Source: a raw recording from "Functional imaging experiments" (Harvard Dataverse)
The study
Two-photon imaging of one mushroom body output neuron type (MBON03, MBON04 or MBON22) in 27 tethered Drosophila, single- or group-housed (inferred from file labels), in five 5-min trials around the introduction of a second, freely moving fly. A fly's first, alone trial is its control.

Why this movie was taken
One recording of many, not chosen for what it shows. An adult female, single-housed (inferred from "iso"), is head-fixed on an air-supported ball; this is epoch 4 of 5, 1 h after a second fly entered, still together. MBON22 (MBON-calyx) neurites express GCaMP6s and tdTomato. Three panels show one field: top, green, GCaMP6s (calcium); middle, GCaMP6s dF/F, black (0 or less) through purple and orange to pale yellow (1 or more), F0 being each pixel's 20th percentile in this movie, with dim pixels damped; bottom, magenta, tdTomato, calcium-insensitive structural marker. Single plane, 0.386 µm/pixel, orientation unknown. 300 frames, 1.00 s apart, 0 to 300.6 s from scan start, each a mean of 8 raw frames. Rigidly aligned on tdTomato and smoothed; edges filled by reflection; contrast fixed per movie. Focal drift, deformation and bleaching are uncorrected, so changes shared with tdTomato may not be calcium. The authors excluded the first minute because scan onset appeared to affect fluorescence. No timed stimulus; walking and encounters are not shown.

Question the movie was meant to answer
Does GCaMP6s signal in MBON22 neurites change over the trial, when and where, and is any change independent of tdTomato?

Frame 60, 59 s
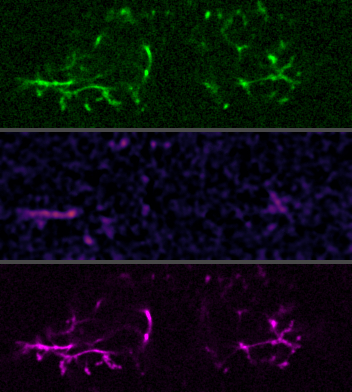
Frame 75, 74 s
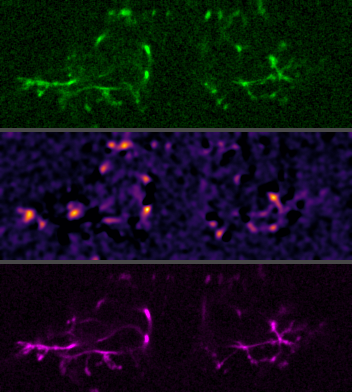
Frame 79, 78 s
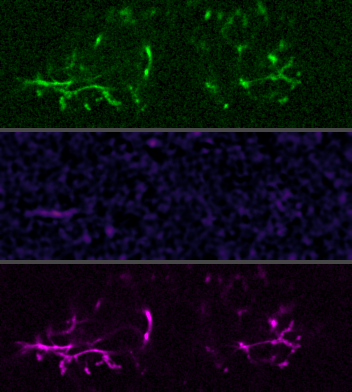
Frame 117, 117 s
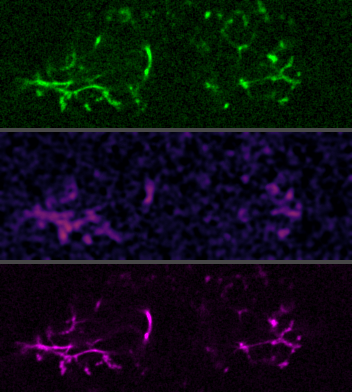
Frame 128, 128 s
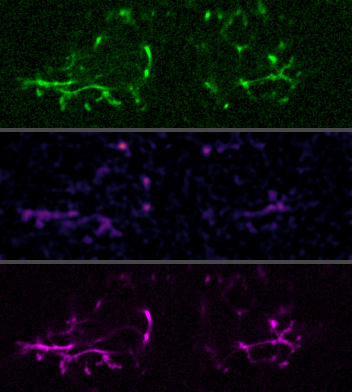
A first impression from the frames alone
Irregular calcium swings lasting several seconds, shared by both groups, with no timed stimulus. GCaMP6s rises and falls along whole branches of both groups within the same second (bright at 103, 117, 140, 180, 214 and 292 s; near or below baseline at 68, 93, 223, 257 and 274 s), while tdTomato keeps nearly the same branches. The notes found that the swings survive comparison with tdTomato and removal of the common glow. Known: MBON22 is described as one cell per hemisphere. Inference: if the groups are the two hemispheres, the synchrony needs common input or bilateral coupling; if they are one arbor, it may just be a spreading depolarization.

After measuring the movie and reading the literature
Left and right branches brighten together
In one tethered fly, labelled memory-circuit branches left and right of an image symmetry line, probably the brain's midline, brighten and dim together in all five recordings, including one made before any second fly was present; why they do so is untested.

What is missing comes first. No single-cell label, calcium-insensitive control, walking trace or second fly was available, so cell identity and cause are inferred, and everything below is one animal.

In this fly, tdTomato-rich branches described as MBON22 brighten and dim in GCaMP6s with no timed stimulus. The ratio varies by 10.5% on the left and 7.5% on the right while tdTomato varies by 1.6%, and the sides correlate at 0.96. Of 20 left peaks, 17 have a right peak within one frame, against at most 13 for shifted traces. Frame-to-frame changes agree too (0.89), so slow drift is not the reason. Focus and deformation patterns in tdTomato explain about a quarter; the remainder is still shared at 0.95. The effect occurs in all five recordings and is strong when the fly is alone, so the second fly is not needed. Swings are small at 2 h (3.8%), a single recording that could reflect state or plane.

The claim needs narrowing. Lateral branches on both sides behave nearly as one, but the inner right branches couple less (0.69-0.78), as does the left medial arc (0.79-0.82). A side-specific remainder of about 3% repeats between pixel halves. Greener boutons among the branches barely follow here (r 0.15 and 0.06), yet in three other epochs they follow weakly, at 7-15% of the branch amplitude. That small shared part may be glow or real; it is too small to explain the branch swings. One listed dim time, 223 s, is not a trough.

The reader proposed common drive to two hemispheres or spread in one arbor. The image is mirror-symmetric, so the groups are probably left and right. MBON22 terminals are published as bilateral in the crepine (PMC4273437). If this plane holds them, each side carries both cells and synchrony follows from wiring. Noise-corrected between-side correlation (0.976) matches that within the left (0.971), as expected, but two cells under strong common drive would give the same, and the side-specific remainder leaves room for that. I put bilateral wiring at 0.6.

One-second averaging hides shorter lags and favours synchrony, but cannot create green-only swings of several seconds. The driver is unknown: walking is a lead, since it raises activity in most fly brain regions (PMC10168698), and was not tested. The source paper was not found, and ten searches found no report of spontaneous MBON22 activity. What is left as new is a modest description in one fly.

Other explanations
1. Two separate unilateral arbors synchronised by common input or coupling: 0.2. For: r 0.96 without lag fits; the side-specific residual fits two cells. Against: published bilateral terminals make it unnecessary. Not separable here.
2. Focus or brain motion: 0.05 as main cause. For: tdTomato patterns predict 25-38% of the ratio in four epochs, green-red r 0.44-0.56 here. Against: residual L-R r 0.95; at 2 h red SD was larger (2.5%) with small swings (3.8%).
3. Green gain, stray light or shared glow: 0.02 as main cause. For: green-rich structures follow weakly in three epochs, slope 0.07-0.15, and ratio-background r is -0.26/-0.27 in the alone epoch. Against: a gain change would give slope near 1; here slope is 0.02-0.07 and background r 0.12.
4. Calcium-independent green change (for example pH): 0.03. Untested without GFP.
5. Fluctuating branches belong to another cell in the driver line: 0.1. Two G/R classes with different behaviour; which is MBON22 is unproven.

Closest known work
Nearest: PMC4273437 (passages opened): same cell type, one per hemisphere, terminals bilateral in crepine. It explains the synchrony if this plane holds those terminals; it has no physiology in the passages read. Left as new: stimulus-free, two-sided activity in one fly.
PMC10168698 (passages opened): activity in most brain regions rises with spontaneous walking. Same: no stimulus, adult fly; differs: not MBON22, walking measured.
PMC7606933 (passages opened): mushroom body extrinsic neurons of walking bumblebees vary with behavioural state; other species, spikes.
PMC12889419 (passages opened): larval MBON odour responses range from one-sided to near-symmetric; evoked, larval.
PMC7909955 (passages opened): lists MBON22; no laterality or activity in passages read.
PMC4909397 (passages opened): gap junctions of Kenyon cells and MBON-beta'2mp; not MBON22.

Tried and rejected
Chance alignment: rejected by circular shifts in all five recordings. Motion as sole cause: rejected by red-component regression. Gain or glow as sole cause: rejected by slopes of green-rich structures, though these are not flat in every epoch. High-pass filter artefact: rejected, frame differences correlate 0.89. Saturation: same result without saturated pixels. Averaging of 8 raw frames to 1 s and the display processing act before my analysis: averaging can hide lags below a second and raise synchrony, but cannot create green-only swings of 5 s. Spatial smoothing cannot link groups tens of pixels apart. Rigid alignment leaves deformation, handled only by regression. Single plane, no projection. Second fly as requirement: rejected. Fixed rhythm: dominant periods about 48, 48, 80, 17 and 13 s differ by epoch.

